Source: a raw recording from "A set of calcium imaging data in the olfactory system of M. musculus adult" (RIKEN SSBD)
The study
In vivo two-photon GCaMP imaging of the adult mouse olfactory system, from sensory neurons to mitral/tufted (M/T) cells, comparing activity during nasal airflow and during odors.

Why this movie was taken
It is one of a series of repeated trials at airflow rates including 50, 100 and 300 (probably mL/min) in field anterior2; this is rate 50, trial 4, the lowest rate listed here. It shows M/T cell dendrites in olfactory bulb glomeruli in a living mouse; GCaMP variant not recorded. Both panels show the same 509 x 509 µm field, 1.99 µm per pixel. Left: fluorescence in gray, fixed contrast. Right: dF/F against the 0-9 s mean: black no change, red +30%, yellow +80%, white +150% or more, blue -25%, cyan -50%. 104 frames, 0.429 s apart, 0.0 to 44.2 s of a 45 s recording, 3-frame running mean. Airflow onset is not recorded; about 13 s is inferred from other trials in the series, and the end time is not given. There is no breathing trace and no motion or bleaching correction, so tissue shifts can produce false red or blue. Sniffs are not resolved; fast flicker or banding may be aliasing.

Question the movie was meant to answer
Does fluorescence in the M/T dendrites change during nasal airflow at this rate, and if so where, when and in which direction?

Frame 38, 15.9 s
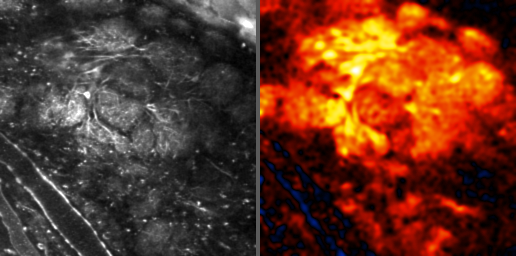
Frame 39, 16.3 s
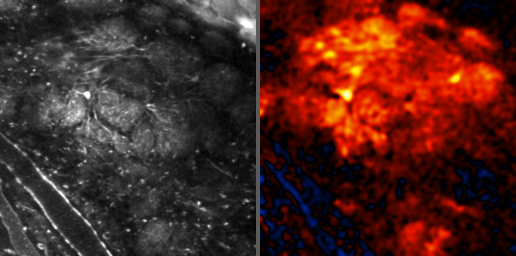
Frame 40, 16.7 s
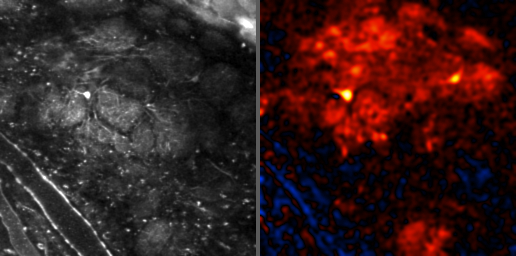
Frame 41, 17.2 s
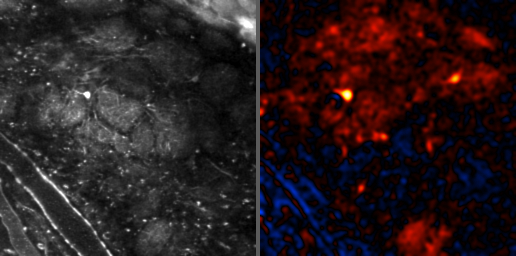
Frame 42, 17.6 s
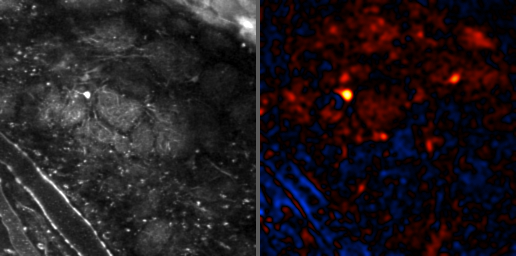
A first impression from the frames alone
A single cell stays near maximal while its glomeruli empty. Seen: the cell brightens at 15.9 s and stays near 140% at 16.3-17.6 s with a bright process while nearby tufts return to near rest. It is still about 75% at 18.9 s. Its position is fixed. Inference: prolonged spiking or a calcium plateau, probably in an external tufted or another juxtaglomerular cell. A cell firing on after the brief onset could carry a short memory of the air, or drive the interneurons that end the tuft response.

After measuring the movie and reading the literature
Two bulb cells light up as neighbours quieten
In a mouse smell centre responding to air blown through the nose, one small cell peaked later than its neighbours and a second peaked after most of them had gone quiet, in all six recordings examined from one field, at three airflow settings; why they do so was not tested.

Tests that cannot be run come first. The cause, the cell type and any effect on the tufts are untested: there is no recorded air end, no breathing trace, no electrical recording and no movie without airflow. What follows is about two cells in one field.

The reader's cell is real. In the main movie the tufts peak at 14.6 s and are near rest by 17.6 s, while this cell holds near 1.6 from 15.9 to 17.6 s and is at rest by 21.4 s. The flat top is partly gray-level clipping; the dF/F panel has a rounded, equally late peak. A second cell about 36 um away, which the reader missed, rises later and peaks at 21.0 s.

Both cells peak late in 6 of 6 movies, counting the main one. The second cell's peak moves with rate: about 20-21 s at 50 (3 of 3), 26-27 s at 100 (2 of 2) and 28.7 s at 300 (1 of 1). At 100 it is weak, no larger than its early bump. It is therefore not a fixed delay from onset. The first cell is less clear: its peak of 16.3 s in five movies fits a fixed delay, and at 300 it is already near 1 during the air before rising to 1.66.

The second cell's rise follows the decline of the left and top glomeruli by about 1-2 s in 6 of 6 movies, but five other regions do not fit tightly. The link was found after the fact, and with a lower threshold the left glomerulus at rate 50 is still slightly active when the cell rises. I therefore claim that it follows decline, not that it waits for silence.

Could the processing have made this? The 3-frame mean spreads events by about 0.4 s either way, too little for delays of several seconds. Display clipping flattens the first cell only. Blur and out-of-focus tuft light can add an early bump, not a late compact peak. The movies are whole fields, so excerpting is not an issue. Focus is not perfectly stable: some spots change by 20-40%, mainly at 300, and one darkens near the first cell. The somata clear more slowly than tufts, which could lengthen the response, but cannot make it start to rise as tufts fall.

OFF-like responses are the best description for the second cell, and a late, mixed response for the first. Release from inhibition is a plausible but untested cause. OFF juxtaglomerular cells are already published for odours (PMC3578271, opened). What remains is the airflow case and the repeatable order of two cells, in one field. This is a new case of a known kind, and the source paper could not be read.

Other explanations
Slow clearance: partly open. Tufts fall from 80 to 40% of peak in 0.43-0.86 s at rate 50, soma 1 in 0.86-1.29 s (clipped), soma 2 in 0.86-2.15 s, and at 300 the somata take 2.15 and 4.29 s. So somata do clear more slowly, which could lengthen the signals, but cannot make them rise while tufts fall. As the whole explanation about 5%; as a contributor to duration, likely.
Focus shift: in-plane motion under 0.4 px (50, 100) and up to 0.6 px (300). At 50_4 114 puncta change by a median of -2%, range up to +30%; at 100 the same test is uninformative because active tuft lies in the sample (max +92-94%). At soma 2's peak, local spots are mostly within 0.1 at 50 and 100, but at 300 some rise 0.21-0.43 and one falls 0.22. About 5%.
Air-offset or breathing response: stimulus end and breathing are not recorded. Cannot be excluded; about 25%.
Reader's 'memory' or interneuron drive: calcium at 2.3 Hz with 3-frame averaging cannot show spikes or plateau potentials. Soma 2 peaks after most tufts decline, so it is unlikely to end them; soma 1 begins rising during the tuft response, so that role is not excluded for it. About 15%.
Fixed delay from onset: excluded for soma 2 (peaks 19.7 to 28.7 s); soma 1's first peak is consistent with a fixed delay at 50 and 100 (5 of 5).

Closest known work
Nearest: PMC3578271 (opened). Same: in vivo two-photon OFF juxtaglomerular cells (3% of responding cells), OFF latency following stimulus duration, rebound firing after odour in 4 of 7 inhibited cells. Differs: odours, dye indicators, known stimulus times. Left as new: airflow without added odour and the repeatable order of two cells, in one field.
PMC4219419 (opened): mitral cells occasionally give off-responses, glomerular-layer interneurons rarely.
PMC6397951 (opened): some glomeruli peak long after odour ends.
PMC3610170 (opened): odour offset can give apparent responses through sniff bursts; a caution here.
PMC8059884 (opened): slow and prolonged glutamate signals onto M/T dendrites.
PMC6597857 (opened): no match to the words searched.

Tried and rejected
Clipping: found, explains only the exact flat top. Neuropil: ring subtraction removes soma 2's early bump but not its late peak; soma 1's partial signal at 300 (0.93-1.06 at 17-23.5 s) may include it. Central glomerulus as driver: correlation 0.89 at 300 but -0.22 to 0.42 in the other five. My earlier wording that other puncta do not brighten held only for some movies. First script failed on import.

